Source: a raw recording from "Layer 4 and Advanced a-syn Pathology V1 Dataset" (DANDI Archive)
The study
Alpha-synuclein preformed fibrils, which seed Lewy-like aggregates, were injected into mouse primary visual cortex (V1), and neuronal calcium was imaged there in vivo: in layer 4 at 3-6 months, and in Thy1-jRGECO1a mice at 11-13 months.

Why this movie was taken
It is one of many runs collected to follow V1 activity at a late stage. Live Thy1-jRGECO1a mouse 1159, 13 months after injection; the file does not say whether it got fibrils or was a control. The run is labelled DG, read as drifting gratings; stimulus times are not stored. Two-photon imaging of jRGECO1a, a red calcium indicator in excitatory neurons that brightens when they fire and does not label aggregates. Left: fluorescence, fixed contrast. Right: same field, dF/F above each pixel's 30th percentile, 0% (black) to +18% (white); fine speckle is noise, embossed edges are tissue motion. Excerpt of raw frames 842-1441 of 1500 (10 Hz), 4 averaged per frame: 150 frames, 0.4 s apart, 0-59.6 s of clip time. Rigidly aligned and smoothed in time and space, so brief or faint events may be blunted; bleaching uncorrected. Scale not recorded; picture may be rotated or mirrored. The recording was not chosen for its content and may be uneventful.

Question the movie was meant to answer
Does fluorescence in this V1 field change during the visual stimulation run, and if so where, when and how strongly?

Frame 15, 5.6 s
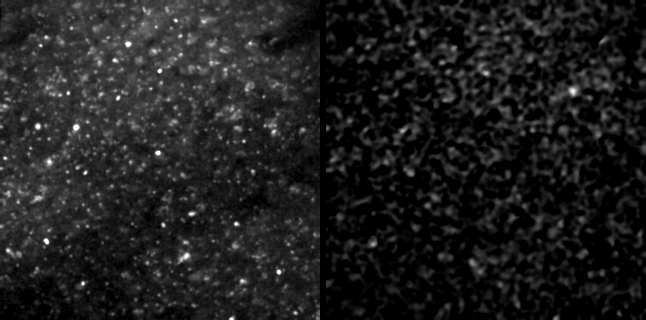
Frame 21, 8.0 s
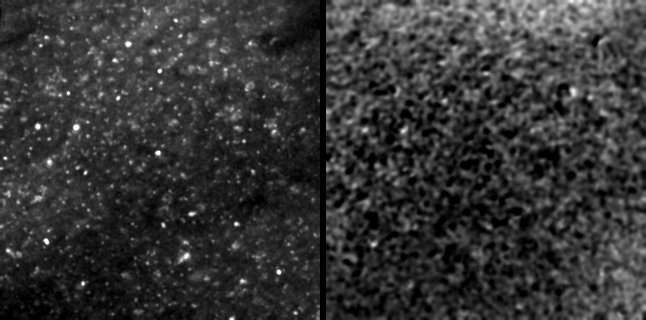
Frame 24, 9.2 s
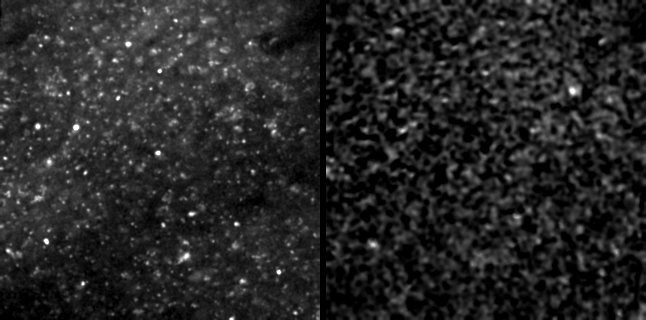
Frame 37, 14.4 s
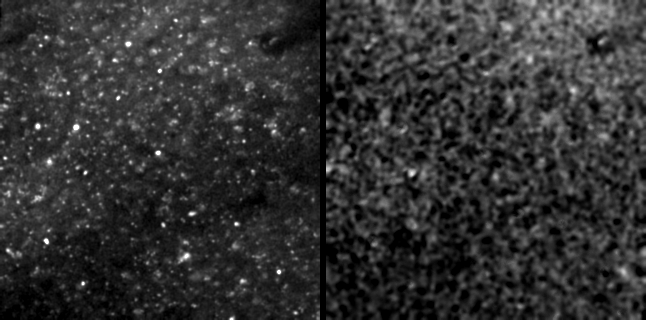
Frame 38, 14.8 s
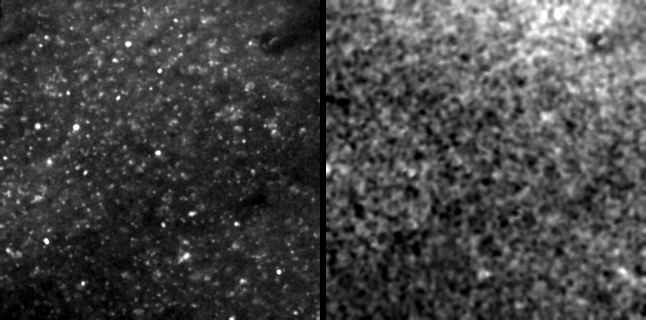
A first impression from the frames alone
Neuropil rises on a strict 4 s clock while no cell body visibly follows it. Seen: thirteen brief diffuse rises from about 4.3 to 52 s, spaced close to 4.00 s with 0.1-0.2 s scatter, about 4-7% at one corner and usually 1-2% centrally. Most leave puncta contrast unchanged. Established: neuropil in V1 can follow gratings more reliably than single cells. Inference: a visually driven population or axonal signal survives in a 13-month field with no clear somatic transients, and the responding patch may be the retinotopically matched part. Stimulus times are absent, so the drive is inferred from regularity and from the same period in other grating runs.

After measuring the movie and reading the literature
Diffuse visual-cortex glow pulses every four seconds
In one mouse imaged 13 months into an alpha-synuclein study, the fine tissue between cells brightened briefly every 4.0 seconds, 13 times in a row and mostly in one corner of the view, which fits an ordinary response to each visual stimulus although stimulus times were not stored.

What cannot be tested comes first: there is no stimulus log, blank run or display-off run, so the cause is inferred. Two of four other grating runs do not support a fixed stimulus clock: 553 has no rhythm and 707 an ambiguous one at another phase.

The pulse itself is real. In the bottom-right corner 13 of 13 peaks from 4.3 to 52.2 s fit a period of 4.001 s with 0.12 s scatter. Steps are 2.7-7.2% there and about 1% in the centre, where two of 13 are negative. The corner is strongest but does not lead in time. The largest event in the clip, at 14.8 s, is off the clock.

The best explanation is a population calcium response to each stimulus. The same period is clear in a second run of this mouse and one of another mouse. It is missing from a spontaneous run, where the corner rhythm, when added to the data, is recovered, though the weak field-wide one would not be. Counted from recording start, the three clear runs peak at 0.39, 0.33 and 0.75 s modulo 4 s, a chance of 0.033 and about 0.12 if the ambiguous run is included, so this is only suggestive.

Processing is unlikely to have made it. Alignment leaves no locked shift. Averaging to 0.4 s could alias a 2.25 or 2.75 Hz rhythm, but a stable one in two mice is unlikely. A display-scan beat would give a phase ramp down the frame, and none is seen. Smoothing broadens the pulse and the high-pass filter exaggerates its undershoot. Display clipping spoiled my first vessel test, which was redone.

Laser or gain cycling would scale bright puncta equally; they gain a fifth as much. Display light would add equal counts everywhere, whereas amplitude runs from 0.39 to 2.37 counts in a reproducible map. But a uniform leak of about 0.4 counts fits the flat vessel profile in this movie, so the central pulse is insecure.

'No cell body follows' is true only within sensitivity: no excess of locked spots here, but a 10% response in a small cell is 3.5 sd, and the sister run 459 has 12 locked spots against a null maximum of four. Whether the source is neuropil, axons or out-of-focus cells, and whether the corner is retinotopically matched, is untested. Nothing bears on alpha-synuclein, since injection status is unknown.

The nearest paper opened, PMC5519560, shows neuropil following gratings more reliably than cells in young mice. Only the setting is new.

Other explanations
1. Display light reaching the detector: about 8% as the main cause at the corner, about 40% as a substantial part in the centre. Against: a leak adds the same counts everywhere in a raster scan, yet blocks run 0.39-2.37 counts in a reproducible map. For: in this movie's vessel window the amplitude is flat (0.82 to 0.78 counts while F rises from 68 to 126); in 459 it falls (0.85 to 0.51) but not to zero. A leak up to about 0.4 counts is not excluded.
2. Laser or gain cycling, about 2%: puncta should gain with the background but gain one fifth as much.
3. Stimulus-locked axial motion, about 4%: lateral shift at null, puncta contrast at its null edge.
4. Blood-flow signal, about 3%: a 1 s positive pulse is too fast and of the wrong sign to lead (established knowledge).
5. Spontaneous or breathing rhythm, including one aliased by the 0.4 s averaging (e.g. 2.25 or 2.75 Hz), about 3%: hard to fit with a 4.001 s period in three runs from two mice.
6. Beat between display refresh and scan, about 1%: should give a phase ramp down the frame; row bands peak at 0.28-0.49 s.

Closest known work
PMC5519560 (opened, passages and Methods), the nearest: drifting gratings in mouse V1 layer 2/3 evoke neuropil responses stronger and more reliable than neighbouring somata, highly correlated over the ~200 µm tested; vessel-lumen signal is about 0.6 of surrounding neuropil, so lumen signal alone does not prove a leak. Same: reliable diffuse response. Different: mice 4-8 weeks old, OGB or GCaMP6s, no alpha-synuclein, stimulus times known. Left as new: only the setting (red indicator, late-stage fibril study).
PMC6181368 (opened, passages): Thy1-jRGECO1a mice respond to drifting gratings in V1; indicator accumulates in lysosomes, giving background fluorescence. Different: analyses cell bodies after neuropil subtraction.
PMC8643497 (opened, passages): in vivo GCaMP6s nine months after striatal fibril injection; passages found under visual, grating and neuropil show only neuropil correction and reference titles.
PMC11002944 (abstract only): visual responses in Thy1-GCaMP6s visual cortex; no synuclein.

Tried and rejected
First vessel test: zero amplitude in the darkest part of the 459 dark area and an intercept near 0. Those pixels are clipped at black, so it was discarded and redone with never-clipped pixels; the result is inconclusive.
Orientation-like spatial patterns repeating at any cycle lag: none convincing.
Clock-locked soma-scale spots: 1 in main against null mean 0.7 per map (max 4); but 12 in 459 against null maximum 4, several on bright spots, which goes against 'no local structure follows' in that run. Single-cycle events above 5 sd: 0.64 per cycle on the clock, 0.40 off it, not a usable difference.
Largest local changes: slow drifts of puncta and one ring-shaped cell at (84, 241) fading over about 30 s, none on the clock.
Phase clustering as strong evidence: withdrawn after the chance calculation.

